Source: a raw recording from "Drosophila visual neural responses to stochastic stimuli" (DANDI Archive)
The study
The authors image neurons of the motion-detection circuit in the optic lobe of living fruit flies by two-photon microscopy during visual stimulation. They alter ion channel expression in single cell types and ask how the timing of excitatory and inhibitory inputs relates to the speed tuning of motion detection.

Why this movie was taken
It is one of many recordings, not chosen for what it shows, and may be uneventful. It shows axons of Tm3 neurons, excitatory medulla inputs to T4, in a female with RNAi against the calcium channel cacophony in Tm3. The collection also has slowpoke RNAi and control flies. GCaMP6f brightens as calcium rises. One grey panel, fluorescence only; 195 frames, 0 to 59.69 s, about 0.31 s apart at the stated 13 Hz (the series header says 3 Hz, taken to be an error). It is an excerpt (raw frames 9775-10554 of 11577), each frame an average of 4, which blurs fast changes; smoothed by 1 px, enlarged 2x, fixed contrast. Stimulus content and times during the clip, and the scale, are not recorded. Frames appear already motion-corrected, so black margins and jumps can occur; bleaching is uncorrected. Horizontal stripes or uniform flicker are probably stray stimulus light. The picture may be rotated or mirrored.

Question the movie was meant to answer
How does calcium in Tm3 axons behave over time during visual stimulation when cacophony is targeted by RNAi?

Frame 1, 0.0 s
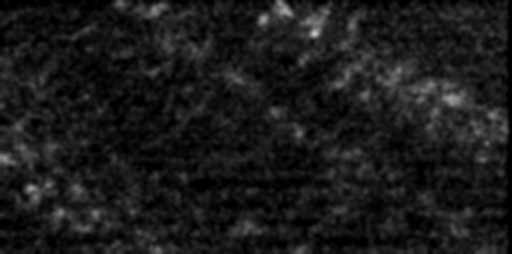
Tm3 neurons are columnar cells of the fly's ON pathway: they depolarise to brightening, driven largely by L1, and send axons through the medulla, where they release acetylcholine onto T4 dendrites in the deepest layer, M10. T4 compares this excitation with differently timed inputs, including inhibition, from neighbouring columns to compute motion direction. In many fly synapses, Cacophony, the Cav2-type channel, admits the calcium that triggers vesicle release. Knocking it down in Tm3 should therefore weaken or reshape the terminal calcium signal, and with it the timing of excitation reaching T4. GCaMP6f reports that calcium, though it cannot separate Cacophony's contribution from other channels or internal stores, and the degree of knockdown is not shown here.

At this moment the Tm3 arbors are mostly dim, with signal confined to small clusters along a diagonal band and a second group on the opposite side of the neuropil, probably swellings of separate columns or layers. Thin, faint processes between them may be axon shafts. The brightest swellings could hold more calcium, more indicator or more membrane in focus; one frame cannot tell. So the axons appear to be at low or modest calcium, without a synchronous response across the population, but their true baseline is still unknown.

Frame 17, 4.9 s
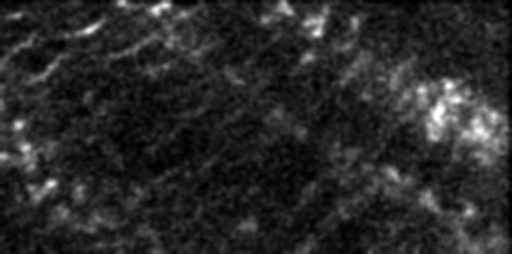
After about four seconds at a steady baseline, Tm3 axons raise their calcium across much of the population, probably because the visual stimulus has just changed. Through 4.0 s the regular faint striping suggests a steady display; from 4.3 s irregular background flicker replaces it, and calcium climbs within the next half second. The low signal at the start therefore looks like these axons' resting level. With stray light allowed for, GCaMP6f roughly doubles or more by 4.9 s in the main row and in a second, parallel row beside it, thin processes in the upper part of the opposite group light up, and the upper mid-band swellings gain about 40%. The opposite group's lower swellings stay near rest, so the rise is local calcium entry rather than added light.

Because medulla columns map visual space, the silent swellings probably belong to columns that received no effective brightening yet. The two parallel rows may be different layers of the same Tm3 columns. Calcium can clearly still enter these axons despite the RNAi, through residual Cacophony, other channels or stores; without a control, any weakening cannot be judged.

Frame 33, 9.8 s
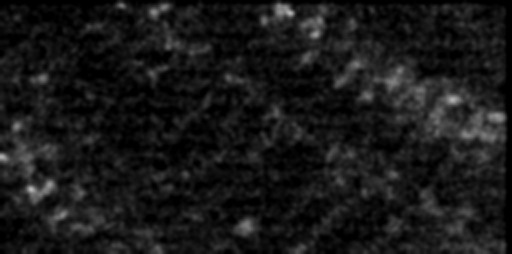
The responsive Tm3 axons recover and load again while the light keeps flickering: the main row falls most of the way to rest by 6.2 s, brightens strongly at 6.5 s and is low by 8.3 s, with weaker loads at 8.6 and 9.2-9.5 s. Only at about 9.5 s, when the steady striping returns, do the axons start to settle, and at 9.8 s they are still slightly above rest. Calcium entry is therefore repeatable within one stimulus episode, and clearance plus GCaMP6f decay takes roughly a second, although the sampling hides the true kinetics.

By 7.4 s the activity has shifted toward the end of the main row as its inner swellings dim, and the parallel row also stays brightest toward that end. This matched shift supports the two rows being layers of the same columns. Light probably reached neighbouring columns in succession, but unequal decay could look similar.

The upper processes opposite and the upper mid-band swellings do not follow each load: they stay raised through most of the flicker and drop together between 9.2 and 9.8 s, as it ends. Their common course makes calcium driven by the flicker a better explanation than focus, and suggests that they belong to a second set of columns.

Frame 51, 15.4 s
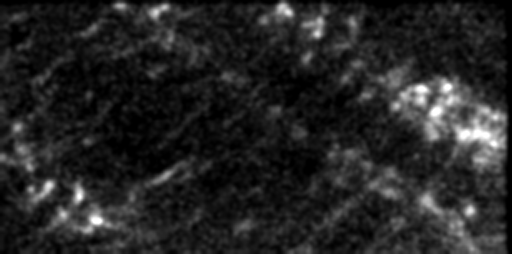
The responsive Tm3 axons rest while the display is steady and take up calcium again once the flicker returns. The main row sits near rest from 10.5 to 14.2 s, apart from a brief load at 12.9-13.2 s that nearly doubles its signal. Flicker resumes at 14.5 s, ten seconds after it first began; the upper processes opposite and the upper mid-band swellings brighten at 14.5-14.8 s, and the main row, with the parallel row, lights up strongly by 15.4 s. Two onsets this far apart suggest a repeating stimulus, about five seconds of flicker and five of steady light, which sets when these axons are active. At 15.1 s a thin process joins the two rows, as expected of layers of the same columns.

The opposite group's lower swellings and a long oblique shaft act on a different schedule. They strengthen weakly at 12.0 s, load strongly at 13.8-14.2 s, fade by 14.8 s and rise again by 15.4 s. Their first load came before the flicker, so it is not simply a response to it; columns viewing another place, or internally driven activity, could explain it. Shaft and swellings rise and fall together, probably because they belong to the same axons. Despite the RNAi, calcium entry remains repeatable.

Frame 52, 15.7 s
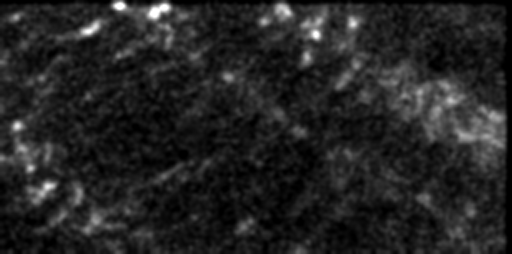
The responsive Tm3 axons cut their calcium signal sharply while the light keeps flickering: within one 0.3 s step the main row loses about two-thirds of its rise above rest, and the parallel row falls almost to baseline. Their shared fall again fits a common drive to the same columns. The depolarisation probably ended, letting pumps, exchangers and buffering win, and the remaining glow is calcium not yet cleared. A brief transient also fits Tm3's known fast, band-pass response to brightening; its duration alone does not reveal an RNAi effect.

Meanwhile the upper processes of the opposite group and the upper mid-band swellings brighten strongly, while the lower swellings and long shaft there fade. The two upper sets rose together at 14.5 s as well, so they probably share a drive, and their columns probably saw brightening just as the main row's lost it. A small tilt in focus could make similar exchanges, but faint structures near both sets show no matching change.

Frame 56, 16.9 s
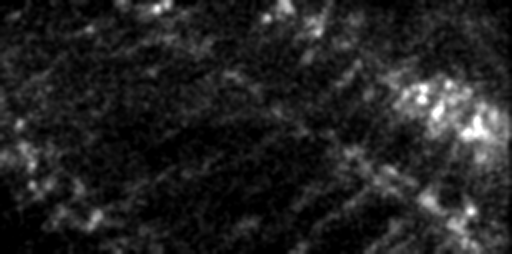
The responsive Tm3 axons load calcium again about a second and a half after their last peak, starting from a level still well above rest. The outer swellings strengthen first, at 16.0 s; inner and outer swellings then climb together at 16.6 and 16.9 s. The parallel row follows, and thin oblique processes beside it become visible, probably axon shafts or fine branches. A second effective brightening during the same flicker would explain this, added to calcium left over from the first. The axons thus respond strongly without full recovery, despite the RNAi.

Meanwhile the opposite group loses signal: its lower swellings and long shaft fade, mostly at 16.6 s, and its upper processes drop at 16.9 s as the main row approaches its peak. Columns viewing different parts of an irregular stimulus would produce this opposition. The image shifts by only a pixel or two here and the field's other structures persist, so tilt is a weaker explanation.

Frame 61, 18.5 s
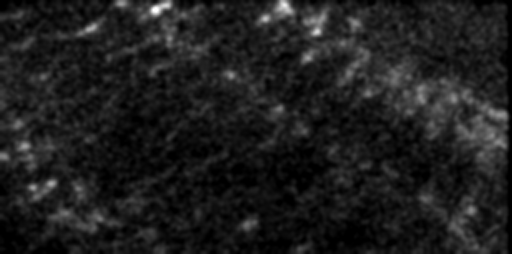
The responsive Tm3 axons hold their calcium high for about half a second to a second, then let it go in stages. The main row's swellings stay bright from 16.9 to 17.5 s, strongest toward the outer end, fall through 17.8 and 18.2 s and are close to rest by 18.5 s. The parallel row falls in the same steps and in proportion, as expected if both rows share one drive.

Sustained or repeated brightening probably kept influx matched to extrusion until the effective drive paused; the background is still flickering, so the stimulus itself had not stopped. The stepwise decay supports clearance plus GCaMP6f decay of about a second. Over the same second the upper mid-band swellings and the upper processes opposite hold or strengthen slightly, so the main row's fall is not a general loss of focus and is mostly calcium leaving.

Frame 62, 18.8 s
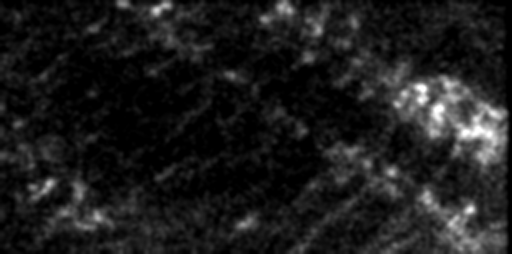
The responsive Tm3 axons take up calcium again within one 0.3 s step, only moments after returning close to rest. Inner and outer swellings of the main row more than double together, without the stepwise start at 16.0-16.6 s or the outward shift at 7.4 s, so an effective brightening probably reached all these columns nearly at once. The parallel row rises with them, and faint oblique processes beside it reappear, probably axon shafts or fine branches. This third strong rise in under four seconds shows that calcium entry is not exhausted by recent activity despite the RNAi, although transmitter release onto T4 is not measured.

The opposite group's upper processes and the upper mid-band swellings dim as these axons light up, as at 16.9 s and opposite to 15.7 s. Columns seeing different parts of a flickering stimulus could produce this recurring opposition. Small repeated tissue movement could contribute, but a more than twofold rise in place is mainly calcium.

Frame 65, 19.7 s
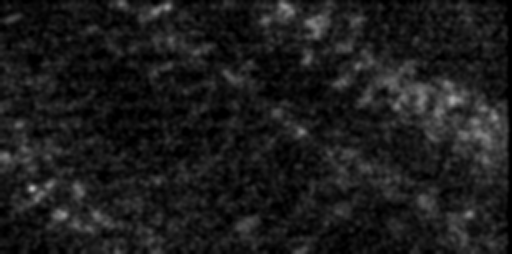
The responsive Tm3 axons finish loading calcium, then clear most of it in about 0.6 s. The main row's swellings reach a peak at 19.1 s, their strongest so far, lose nearly half of that rise by 19.4 s and return to a diffuse, near-resting glow by 19.7 s. The rise that began at 18.8 s therefore continued into a second step. The parallel row and its oblique processes follow the same course in proportion. Without the plateau seen at 16.9-17.5 s, this transient probably reflects a briefer depolarisation.

The fall comes as the background flicker ends: steady striping returns at 19.4-19.7 s, about five seconds after the episode began. The upper processes opposite and the upper mid-band swellings also return to their resting levels by 19.7 s, so both sets of columns lose their drive together when the stimulus changes. Extrusion and buffering then take over, and a focus shift is not needed to explain the shared decline. The opposite group's lower swellings rise only slightly and fade.

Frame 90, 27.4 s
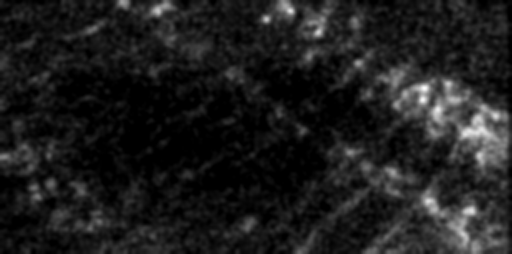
The Tm3 axons rest during steady light and then load calcium at different times in different places. The main row stays near rest from 20.0 to 24.6 s. Late in this quiet stretch, at 22.8-23.7 s, the opposite group's lower swellings and long shaft load alone, as they did before the previous flicker, so their activity is not simply a response to it. Flicker returns at 24.6 s, again ten seconds after the last onset, which makes a repeating stimulus cycle likely. The upper processes opposite and the upper mid-band swellings light up at once; the main row follows and peaks at 25.8 s.

The main row then falls nearly to rest by 26.8 s and loads a second time, bright at 27.1-27.4 s, so these are two separate loads rather than one slow climb. The upper processes and mid-band swellings are bright at 26.8 s while the main row is low, the same opposition as before. Within a flicker episode, irregular brightening probably reaches different columns at different moments. At 27.1 s a thin process joins the two rows clearly, strengthening the idea that they are layers of the same columns.

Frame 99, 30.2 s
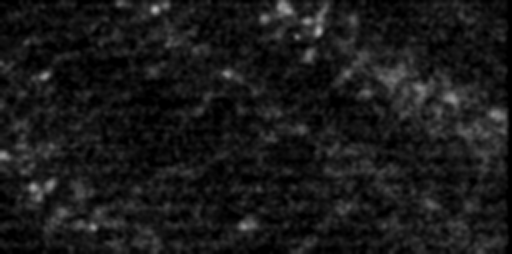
The responsive Tm3 axons keep calcium high for nearly two seconds and release it when the flicker stops. The main row is bright from 27.4 to 29.2 s, dips at 28.0-28.3 s and peaks again at 28.6 s, so repeated brightening probably renewed influx before extrusion could finish. These axons can therefore keep calcium raised despite the RNAi. The signal falls steeply at 29.5 s, as steady striping returns, and is at rest by 30.2 s. The upper mid-band swellings settle with it, and the upper processes opposite follow within one step more, a shared decline that fits the end of the visual drive.

The thin process between the two rows remains visible at 28.3 s and strengthens at 28.6-28.9 s along with the swellings. It thus loads with them, which suggests that it is an axon shaft linking two layers of the same columns. At 29.2 s the parallel row is already fading while the main row is bright. That could reflect layer-specific calcium handling, but one such moment is weak evidence, and a small shift of plane could do the same.

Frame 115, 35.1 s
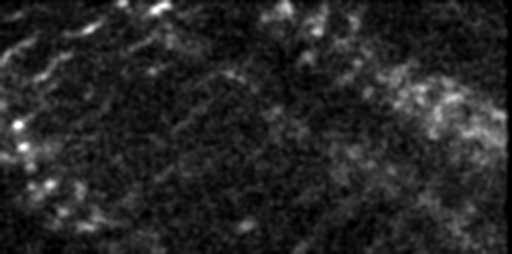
After about four seconds near rest in steady light, the Tm3 axons begin loading calcium across much of the population as the flicker returns near 34.5 s, once more ten seconds after the last onset. Through 33.8 s the main row keeps only a diffuse glow and one brighter swelling, so the fall by 30.2 s was a lasting return to low calcium. At 34.2-34.5 s its inner swellings brighten first, with the inner part of the parallel row, while the outer end stays at rest. By 35.1 s calcium is equally high toward the outer end. In the opposite group, two swellings and several oblique processes light up strongly at 34.8-35.1 s.

The inner-to-outer spread fits brightening that reached neighbouring columns in turn, though unequal rise times could mimic it. Both groups now rise together, so their opposition at 16.9 and 18.8 s is not a fixed relationship. The upper mid-band swellings gain too, as they have at each flicker onset, so this is a broad stimulus-driven response in which separate columns still differ in timing. A simple focal tilt explains such a shared rise poorly.

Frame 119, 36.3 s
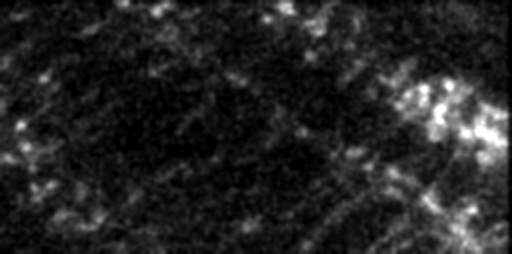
The strong calcium load now passes from the opposite group's Tm3 axons toward those in the main row. The opposite group's two brightest swellings hold their signal through 36.0 s and dim, without going dark, at 36.3 s, while its oblique processes fade over the last two steps. The main row dips to a diffuse glow at 35.4 s, then climbs over three steps to intense, discrete swellings at both its inner and outer ends, far above the modest rise at 35.1 s.

The parallel row and nearby oblique shafts brighten along with the main row, again suggesting linked layers. The stepwise climb probably reflects influx outpacing extrusion during continued drive, so substantial calcium entry persists despite the RNAi.

The leading swellings are not the ones that loaded before the main row at 23.4 s: those were the lower swellings, still in steady light, whereas this pair and the upper processes rose during the flicker. The handover therefore fits effective brightening reaching one set of columns before another within the episode, rather than a fixed order of the whole group.

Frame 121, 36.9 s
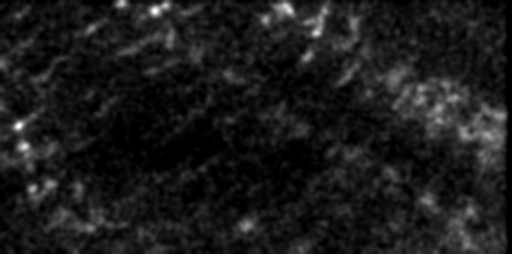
The responsive Tm3 axons lose most of their calcium load within about 0.6 s, so this peak, unlike the plateau at 27.4-29.2 s, was not held. The main row's swellings dim moderately by 36.6 s and steeply by 36.9 s, leaving a speckled glow that probably includes residual calcium. The light still flickers, so influx probably dropped because the effective brightening moved on or ended for these columns, letting extrusion and buffering win.

The parallel row and its oblique shafts fade mostly in the first step, while the main row is still bright. A similar lead appeared at 29.2 s, but most earlier falls were proportional, so faster clearance in one layer or in thinner branches is only a possibility.

In the opposite group, two small swellings are bright again at 36.6 s and remain visible at 36.9 s, when thin processes there and the swellings in the upper mid-band strengthen. These columns probably receive drive at other moments than the main row. A slight tilt could add to the exchange, but other structures in the field keep their contrast.

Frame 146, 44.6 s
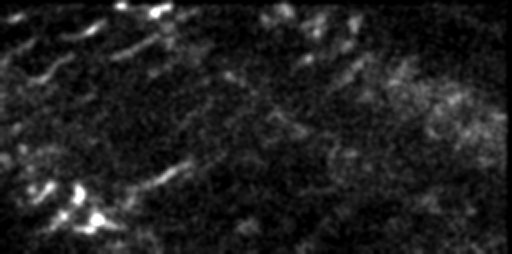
The Tm3 axons finish one flicker episode, settle, and then the opposite group loads strongly on its own. The main and parallel rows reload at once, to a bright peak at 37.2 s, with weaker loads near 38.2 and 39.1 s. Flicker gives way to steady striping at about 39.4 s; the main row declines to rest by 40.3-40.6 s, with only a slight, brief rise at 41.8 s. The speckled signal at 36.9 s was therefore a pause within continuing activity.

The opposite group's lower swellings and long oblique shaft strengthen from 43.4 s and are intense by 44.3 s, while the display is still steady and the main row rests. Several parallel processes above them join only at 44.6 s, as flicker returns. The lower swellings thus load before the flicker, as at 13.8 and 23.4 s, and the upper processes with it, so they probably belong to differently driven columns.

The swellings between these two active zones, including the pair bright at 36.9 s, stay dim. Such selective activation favours calcium entry in particular columns over refocusing. The lit processes are probably axon shafts or branches, with calcium entering there or spreading from nearby swellings.

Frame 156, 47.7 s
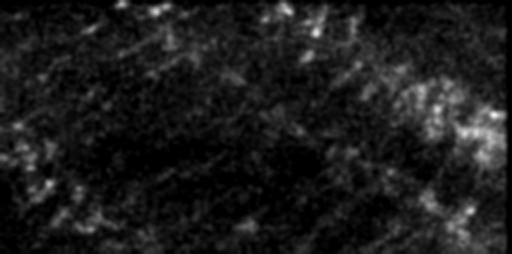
The opposite group's Tm3 axons hold their calcium load for about a second more and then clear it, while the main row loads twice. The opposite group's lower swellings and long oblique shaft stay high through 45.5 s, lose most of their signal together by 45.8 s and are near rest by 46.2 s. Their shared course suggests that shaft and swellings belong to the same axons, with extrusion winning once influx stops.

The main and parallel rows rise only at 45.2-45.5 s, more than half a second after the flicker began. The upper processes opposite and the upper mid-band swellings respond sooner, at 44.6-44.9 s, and peak again at 45.8 s as the main row falls. They then fade gradually, perhaps because their columns receive longer drive. That opposite change, while the lower group also clears, argues against a common loss of focus.

By 47.7 s both rows reload moderately, strongest toward the outer end, while the lower swellings stay dim. Such independence fits separate columns seeing different light histories, with calcium entry still repeatable despite the RNAi.

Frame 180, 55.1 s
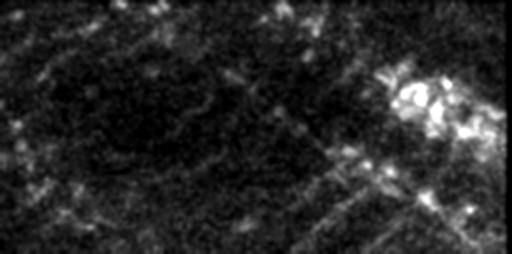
The responsive Tm3 axons load weakly while the flicker lasts, rest in steady light, then take up calcium strongly when flicker returns. The main row fluctuates at 48.6-49.5 s and settles by about 50.2 s, just after the striping comes back at 49.5 s. It then stays a diffuse glow through 54.2 s, apart from a brief rise in its inner swellings at 52.3-52.6 s. Flicker resumes at 54.5 s, again ten seconds after the previous onset, and by 55.1 s the row reaches one of its brightest states, so strong influx persists late in the clip despite the RNAi.

The inner swellings now dominate, whereas the outer end did at 47.7 s, and the parallel row's activity has likewise extended inward, with its oblique shafts lit. This matched shift again fits two layers of the same columns, with light now favouring a different set.

In the opposite group the lower swellings stay near rest, without the load that preceded the flicker at 44.3 s, while the upper processes brighten at 54.8 s, one step after the main row began to rise. Which set leads therefore varies between episodes, as irregular stimulation of separate columns would predict.

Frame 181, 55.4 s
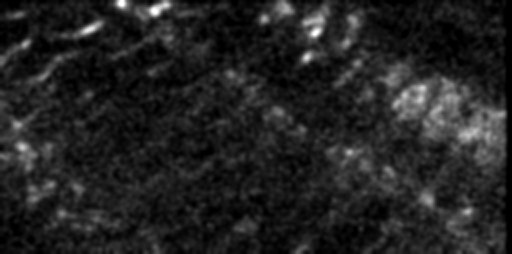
The responsive Tm3 axons lose more than half of their calcium rise within one 0.3 s step, probably because influx dropped and extrusion and buffering took over. The flicker continues, so it was probably the effective brightening of these columns that ended. The main row's swellings fade to a speckled glow in rounded clusters, perhaps single-column terminals, that still holds residual calcium. The parallel row dims in proportion and its oblique shafts almost vanish, without the early fall seen at 29.2 and 36.6 s.

At the same moment the brightest thin processes in the upper part of the opposite group strengthen, and the upper mid-band swellings brighten beside a newly visible neighbour. Their columns are probably loading as the main row's unload. The same exchange occurred at 15.7 and 36.9 s, and the upper processes and mid-band swellings have changed together each time, as expected if they share a drive. A recurring small tilt in focus cannot be excluded, but other structures in the field do not change with it.

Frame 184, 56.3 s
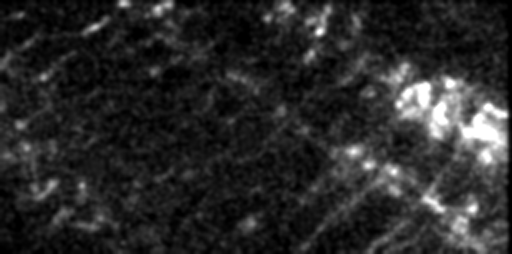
The responsive Tm3 axons finish clearing calcium, then reload strongly within one 0.3 s step. The main row's rounded clusters keep fading through 56.0 s, the inner ones ahead of the outer end, so the glow at 55.4 s did include residual calcium. At 56.3 s inner and outer swellings light up together, more than doubling about 1.2 s after their last peak. Renewed brightening of these columns probably reopened influx nearly at once, and it remains fast and repeatable despite the RNAi.

The parallel row and its oblique shafts rise in the same step, and a thin process again joins the two rows while the swellings are bright, as at 28.6 s. This is what layers of the same columns should do.

Between the two loads, the upper processes opposite and the upper mid-band swellings reach one of their strongest levels, at 55.7-56.0 s; the processes then lose more than half of their signal as the main row rises. The two sets thus alternate within one flicker episode, probably because their columns receive brightening at different moments. The main row's cluster outlines were already recognisable at 55.4 s, which favours calcium as the main cause of its jump.

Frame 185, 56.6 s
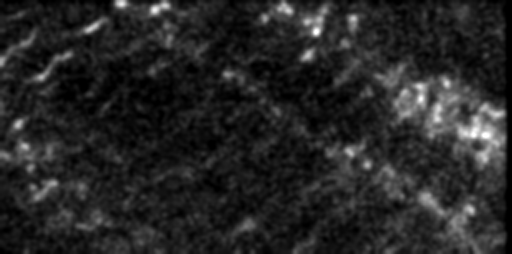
The responsive Tm3 axons lose about half of their calcium rise one step after loading it, making this a pulse rather than a held plateau. A brief depolarisation probably ended, letting extrusion and buffering outpace influx. The main row's swellings dim together but keep their positions, and a ring-like inner cluster stays recognisable, so the plane has not changed completely. The outer swellings remain brightest, perhaps holding more residual calcium.

The parallel row falls in the same step and in proportion, and its oblique shafts and the process joining the rows nearly vanish. Thin branches hold little calcium indicator, so they drop out of sight early without needing faster clearance.

Processes in the upper part of the opposite group and some upper mid-band swellings brighten again, as at 55.4 s. This rapid alternation fits columns driven at different moments by irregular flicker; a small tilt could sharpen it. Because each frame averages about 0.3 s, neither this step nor the one at 56.3 s measures true influx or clearance speed.

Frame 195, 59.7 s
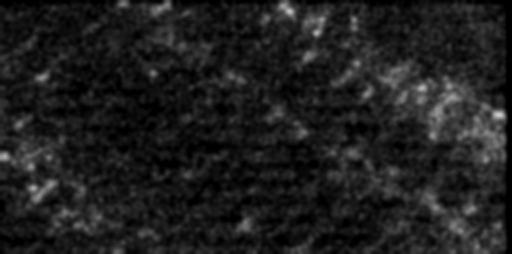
The responsive Tm3 axons keep loading in small steps, then load strongly once more before the flicker ends. After a low at 56.9 s, the main row rises moderately at 57.2 and 57.8 s, drops back by 58.2 s, and climbs through 58.8 s to an intense peak at 59.1 s. Repeated effective brightening probably reopened influx each time, with extrusion winning in between. By 59.7 s the row has lost most of its signal but is still above its resting level. Steady striping returns at 59.4-59.7 s, about five seconds after this episode began, so the final fall fits the end of the drive, as at 19.7 and 29.5 s.

The same clusters, including the ring-like inner one, reappear in place, and the upper mid-band swellings do not brighten with them, which favours calcium over refocusing. The parallel row and its oblique shafts rise and fall with the main row, again as linked layers would.

In the opposite group the pair of swellings strengthens with the main row at 58.8-59.4 s, while the lower swellings stay near rest. Calcium entry thus persists to the end despite the RNAi, but only controls could show whether it is reduced or slowed.

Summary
Tm3 neurons carry brightening signals through the medulla and excite T4; calcium entering their terminals triggers transmitter release. Here, GCaMP6f showed axons following a ten-second cycle. Stray light alternated between about five seconds of irregular flicker, starting near 4.3, 14.5, 24.6, 34.5, 44.6 and 54.5 s, and five seconds of steady striping. In every flicker episode the main and parallel rows, the upper processes opposite and the upper mid-band swellings raised their calcium; in steady light they returned near rest, with only brief rises such as 12.9 and 52.3 s. Within episodes the loads were irregular: main-row peaks came at 4.9, 6.8, 15.4, 17.5, 19.1, 25.8, 28.6, 36.3, 37.2, 45.5, 47.7, 55.1, 56.3 and 59.1 s. Some were brief pulses, others were held (16.9-17.5, 27.4-29.2 s), probably because renewed drive balanced extrusion. The opposite group's lower swellings kept their own schedule, loading at 13.8, 23.4 and 44.3 s, before flicker began. Small tilts in focus cannot be excluded, but other structures kept their contrast through the abrupt changes, so calcium is the main cause.

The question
The movie answers this partly. In this fly carrying cacophony RNAi, Tm3 axons still load calcium repeatedly during what is probably the visual stimulus and clear most of it over roughly 0.5 to 2 s. Averaged over an episode, the main row's signal is about one and a half to more than two times rest; resting level does not fall over the minute, and the last episode is among the strongest, so there is no obvious exhaustion or bleaching. Residual Cacophony, other channels or stores could supply the calcium. The same ten-second alternation of stray light appears in a control fly of this collection, so it belongs to the stimulus, not the genotype. The movie cannot show whether knockdown reduces or slows entry, nor which light change caused a given load: brightness scales differ between recordings, knockdown level and stimulus pattern are missing, and averaging blurs kinetics.

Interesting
First, the main and parallel rows load together (correlation about 0.95), and a thin process joins them at 15.1, 27.1, 28.6 and 56.3 s. They are probably two layers of the same columns; confidence is fairly high. The parallel row fell early at 29.2 and 36.6 s, but most falls were proportional, so faster clearance in one layer is doubtful. Sparse labelling of single Tm3 cells, imaged in volume, would test both.

Second, the upper processes opposite and the upper mid-band swellings form a second set that tends to alternate with the main row within episodes (15.7, 18.8, 26.8, 55.4-56.6 s), though both rise in each episode. Columns probably see different parts of an irregular stimulus; confidence is moderate. Mapping receptive fields and aligning responses to the stimulus, with a calcium-insensitive red marker to exclude movement, would test this.

Third, the opposite group's lower swellings and long shaft load late in some steady periods, so flicker onset does not drive them. They may view something else or be internally driven; confidence in the timing is high, in the cause low. Recordings in darkness would help separate these.

